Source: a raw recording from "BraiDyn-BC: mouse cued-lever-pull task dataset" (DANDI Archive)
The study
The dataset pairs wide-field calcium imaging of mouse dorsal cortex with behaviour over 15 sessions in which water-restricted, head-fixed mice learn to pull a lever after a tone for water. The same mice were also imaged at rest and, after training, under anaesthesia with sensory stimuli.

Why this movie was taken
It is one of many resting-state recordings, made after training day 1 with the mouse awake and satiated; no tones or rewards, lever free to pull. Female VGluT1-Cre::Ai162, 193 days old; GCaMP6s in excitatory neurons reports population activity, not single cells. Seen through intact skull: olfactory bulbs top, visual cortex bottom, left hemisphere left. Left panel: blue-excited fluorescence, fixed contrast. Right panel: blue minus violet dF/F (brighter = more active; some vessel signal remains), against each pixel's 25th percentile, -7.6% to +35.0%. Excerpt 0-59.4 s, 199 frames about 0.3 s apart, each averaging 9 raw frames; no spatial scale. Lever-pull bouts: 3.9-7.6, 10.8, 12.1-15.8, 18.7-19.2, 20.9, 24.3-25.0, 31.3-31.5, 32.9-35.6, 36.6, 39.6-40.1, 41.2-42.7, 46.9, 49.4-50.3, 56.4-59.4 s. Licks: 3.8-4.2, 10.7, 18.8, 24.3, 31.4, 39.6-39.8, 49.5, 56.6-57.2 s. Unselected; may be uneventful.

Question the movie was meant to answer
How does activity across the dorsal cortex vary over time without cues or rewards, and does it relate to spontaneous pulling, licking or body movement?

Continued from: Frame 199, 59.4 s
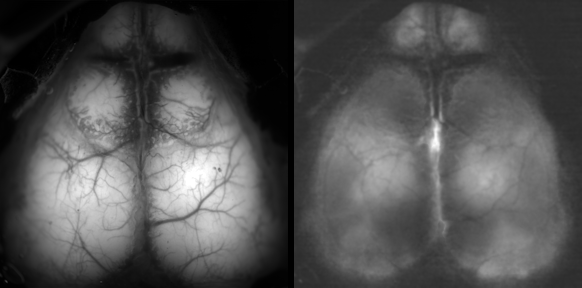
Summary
Excitatory neurons of the dorsal cortex moved between a few recurring bilateral states. Long-range connections and arousal signals could coordinate these, but neither was tested. From a patchy state at 0 s, broad bursts, mostly strongest in frontal and lateral cortex, came at 10.8, 18.6, 21.0, 24.0, 27.6, 31.2, 39.3, 45.0, 47.4 and 49.2 s, with a slower active state at 57.3 s and purely anterolateral frontal flashes at 15.6 and 48.3 s. Most lasted well under 1 s at half height. Several gave way to paired limb or trunk body-sensory patches (19.5, 31.8, 39.9, 50.1 s), which also lasted through sustained pulls (3.9-7.6, 12.1-15.8, 32.9-35.6, 56.4-59.4 s). Troughs often followed bursts by about 1-1.5 s (28.8, 32.4, 48.6 s), through reduced firing, blood absorption or both. Brain displacement was too small to create the bursts, although blood signals may distort their size and decay.

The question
The movie answers this in part. Without cues or rewards, activity varied strongly, from suppressed (28.8 s) to nearly global (31.2 s), and different areas followed different behaviour. Over 2-s averages, body-sensory patches and olfactory bulbs tracked the body load sensor closely (r about 0.9), and the patches did so more than they tracked lever pulling. Anterolateral frontal cortex did not follow body load (r below 0.1). Instead, frontal activity of 11-32% accompanied all eight lick episodes, often starting at or before contact, while pulls without licks at 32.9, 36.6 and 41.2 s brought no burst. Bursts at 27.6 and 45.0 s had neither pull nor lick. Licks always came close to pulls, so mouth and forelimb contributions cannot be fully separated. Frames of 0.3 s cannot separate preparation from feedback, and one minute from one mouse gives weak statistics.

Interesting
1. The olfactory bulbs followed body movement, not frontal bursts, lagging the body-sensory patches by about 0.3 s. The same link appeared in this mouse the day before and, more variably, in two others. Sniffing or breathing during movement may drive it; locomotion also raises bulb oxygenation (PMC6893036), so blood may add. I am fairly sure of the link, unsure of the cause. Recording respiration, and blocking the nostrils, would test it.

2. Lateral patches with small medial frontal ones appeared at 39.0 and 54.9-56.1 s, without pulls or licks and with low body load at the later time. They match the site where activity began after whisker-pad stimulation in this mouse under anaesthesia, though that was one response. Confidence is moderate for whisker cortex and low for whisking. Whisker video and trimming would test it.

3. The brief frontal and global bursts without recorded actions could be tongue or face movements, arousal pulses, or interictal-like events, which some other GCaMP6 mouse lines show as large, brief, widespread flashes (PMC5604087). This line was not tested there, so confidence is low. Mouth video and electrical recording would distinguish them; haemoglobin imaging would separate the following troughs from reduced spiking.

